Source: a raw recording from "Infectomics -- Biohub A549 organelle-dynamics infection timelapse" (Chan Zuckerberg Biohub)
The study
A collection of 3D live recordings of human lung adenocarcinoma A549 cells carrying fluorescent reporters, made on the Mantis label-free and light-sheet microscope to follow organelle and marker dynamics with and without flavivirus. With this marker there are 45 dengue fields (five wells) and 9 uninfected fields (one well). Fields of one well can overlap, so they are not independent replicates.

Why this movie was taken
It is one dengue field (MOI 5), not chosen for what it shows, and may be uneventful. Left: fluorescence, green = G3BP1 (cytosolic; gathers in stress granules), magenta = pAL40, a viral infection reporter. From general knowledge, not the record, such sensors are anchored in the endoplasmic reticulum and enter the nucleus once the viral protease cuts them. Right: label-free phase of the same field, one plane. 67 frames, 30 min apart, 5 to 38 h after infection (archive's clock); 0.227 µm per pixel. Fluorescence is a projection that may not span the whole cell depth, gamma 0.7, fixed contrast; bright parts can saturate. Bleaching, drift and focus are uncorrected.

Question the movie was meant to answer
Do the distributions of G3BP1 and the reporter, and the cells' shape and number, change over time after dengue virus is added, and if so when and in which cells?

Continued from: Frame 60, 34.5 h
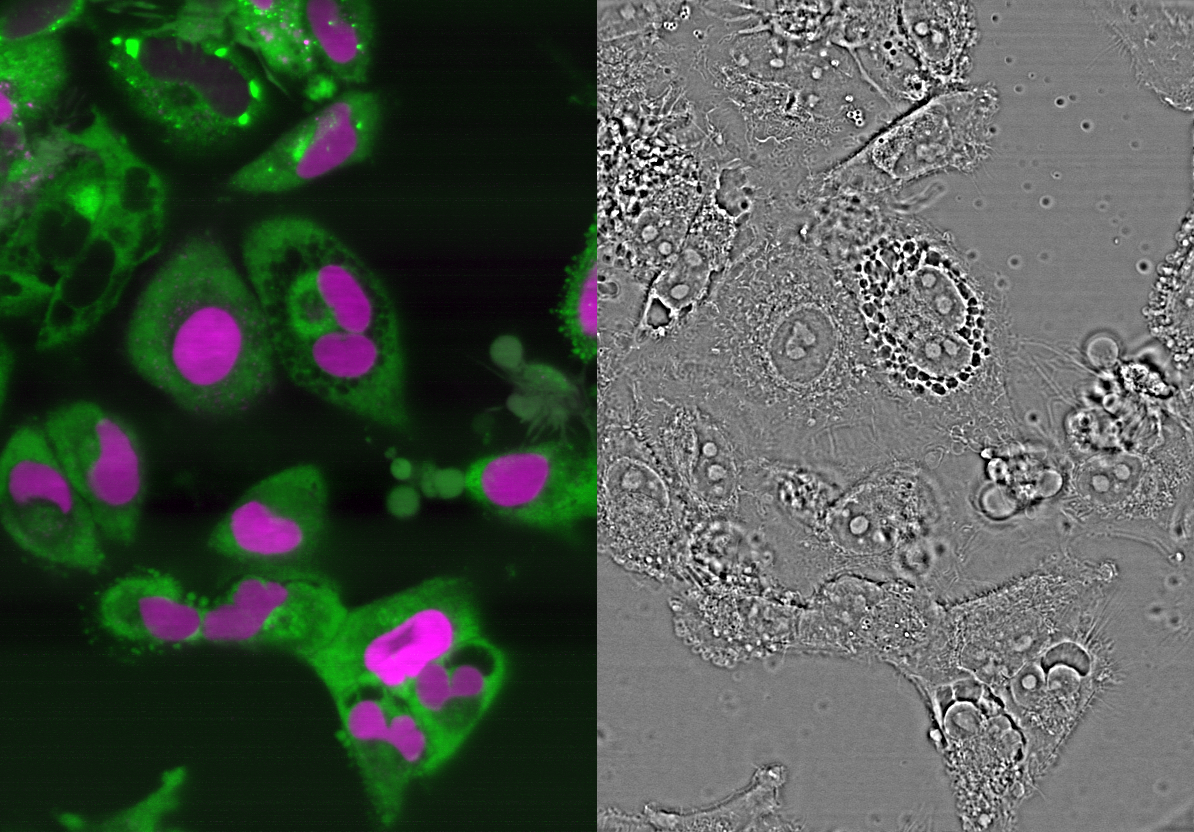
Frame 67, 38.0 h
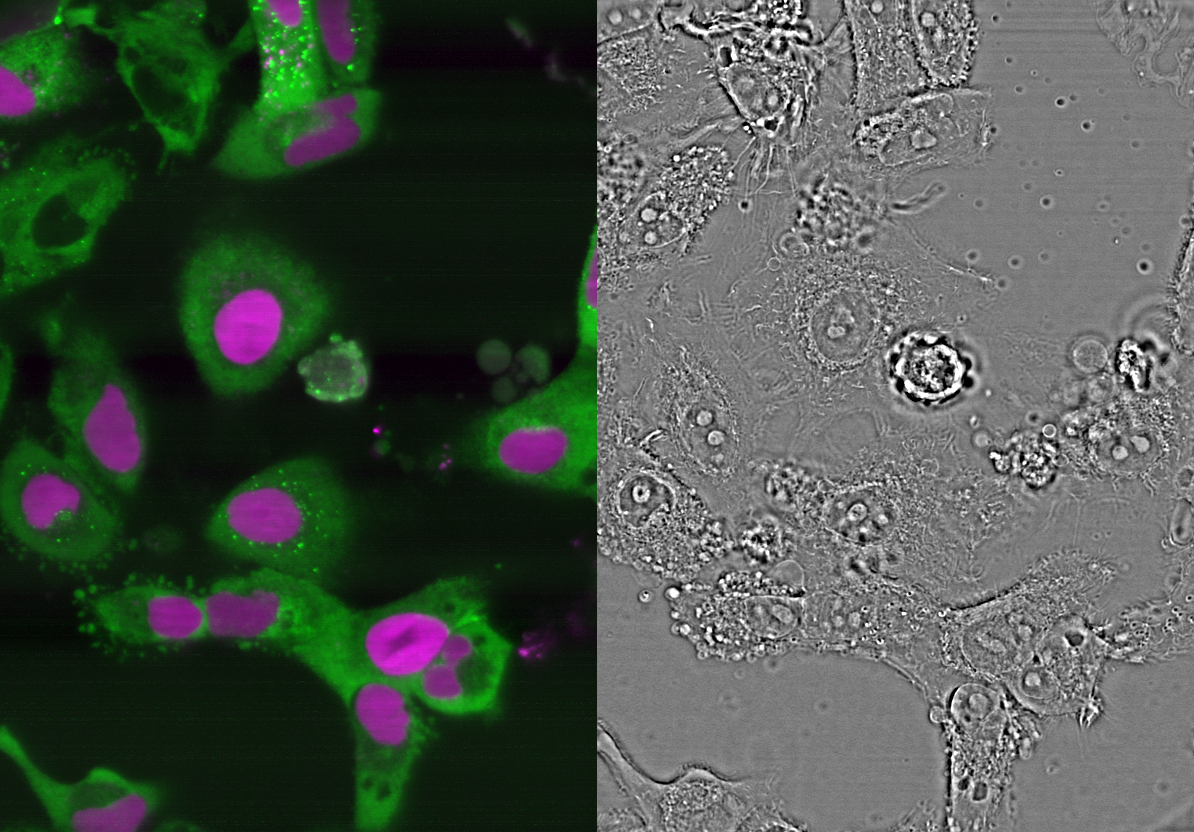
The binucleate cell dies abruptly, the clearest case here of vacuolation preceding death. Still spread and vacuolated at 35.0 h, it shrinks by 35.5 h around a small reporter-positive core, which loses most of its signal by 36.0 h. No daughters form by 38.0 h, so apoptosis fits better than mitosis. Nearby, an older corpse balloons palely, then disappears by 37.0 h, probably through swelling and rupture.

The dim-nucleus upper-edge cell, after prolonged granule cycling, also appears to die. At 35.5 h it collapses into a blebbing, refractile body on retraction fibres with no visible nucleus, and this body persists without forming daughters. The spread cell lying there by 37.5 h is a vacuolated, dark-nucleus neighbour that moves up from the left beside the corpse, so it does not show recovery.

Vacuolation need not kill: the two lower cells lose most of their large compartments and stay attached. The lowest nucleus becomes smoother and more oval, consistent with earlier compression by vacuoles.

Fine G3BP1 foci appear in several reporter-positive cells, while the upper elongated cell's perinuclear clump disperses. Many reporter-positive cells survive to the end, so nuclear reporter does not set one fate; this field alone cannot show whether dengue caused the deaths.

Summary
Dengue's protease probably frees the pAL40 reporter to enter nuclei, while G3BP1 condenses when untranslated mRNA accumulates. At 5 h, G3BP1 was diffuse and most nuclei were dark, with reporter mainly in puncta. Nuclear reporter rose first in the isolated cell from about 7 h, then asynchronously in others; in the hazy-cytoplasm cell it overtook the cytoplasm only at about 27 h. Reporter-positive cells still divided: the original pair did so at 11.5-13.5 h, releasing reporter into the cytosol and regaining it in daughter nuclei. G3BP1 foci, probably stress granules, first appeared at 13.0 h in a dim-nucleus cell, then formed, coalesced and dissolved cell by cell, with both bright and dim nuclei. A multinucleate cell collapsed by 16.5 h, three cells died between 23 and 25 h, and deaths resumed from 31 h. Large vacuoles appeared from 27 h; the binucleate cell died vacuolated at 35.5 h, as did the granule-cycling upper-edge cell without obvious vacuoles, while others lost vacuoles and survived. At 38 h, many reporter-positive cells remained attached, some with fine G3BP1 foci.

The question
Largely answered for the reporter, partly for the rest. Nuclear reporter exceeded cytoplasmic in none of the measurable nuclei at 5 h but in about three quarters by 14 h. A field of another dengue well shifted similarly, whereas in two uninfected fields at most about one nucleus in eight did so at 14 h, and most nuclei stayed dim to 38 h, as they also looked in a third. The shift therefore accompanies infection. G3BP1 forms reversible foci in a subset from 13.0 h (14.5, 20.5, 25.5 h). The other dengue field also had late foci, vacuolated cells and a collapsed cell; the uninfected fields showed no comparable late foci, vacuoles or collapse in the frames sampled, but they share one well and were not followed cell by cell. Shape changes include mitotic rounding, vacuolation and collapse of dying cells (16.5, 24.5, 31, 35.5 h). Divisions add cells and deaths remove them, but cells cross the field edges and the field shifts at 25 h, so no net change in number is established. Nuclear brightness did not predict death. Two dim-nucleus cells with prominent granules died, but the granule-bearing brightest-nucleus cell survived. Nothing here shows that dengue caused an individual death.

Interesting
1. Reporter onset varies by some 20 h between neighbours. The isolated cell's nucleus rises from about 7 h, the trinucleate cell's modestly by 17.5 h, before its division, and the hazy-cytoplasm cell's from about 26 h as its cytoplasm dims. Late or secondary infection, or slow protease build-up, could explain this. The timing is well supported; cleavage itself is not shown, and NS2B3-linked nucleoporin damage reported elsewhere [PMC7354628] could also change nuclear entry. Test an uncleavable sensor, a protease inhibitor and viral-antigen staining of tracked cells.

2. G3BP1 condensation recurs within one cell: the upper-edge cell has foci from 13.0 h, is diffuse at about 18-19.5 h, has foci again from 20 h and collapses at 35.5 h. Intermittent translation arrest, or viral suppression of granules, could produce this; in Huh7 cells, dengue was reported to induce granules only when VCP was inhibited [PMC8857493]. Reversibility is well supported; granule identity is not. Test with eIF2α-phosphorylation and translation reporters, TIA1 staining, PKR knockout and uninfected cells.

3. Vacuolation has divergent outcomes: the binucleate cell dies, while two lower cells lose most of their large compartments. Reversible endosomal or ER swelling, with death only beyond some threshold, is a guess. The divergence is fairly certain, but rests on few cells. Test with ER, endosome and dextran markers plus a caspase reporter, in infected and uninfected wells.

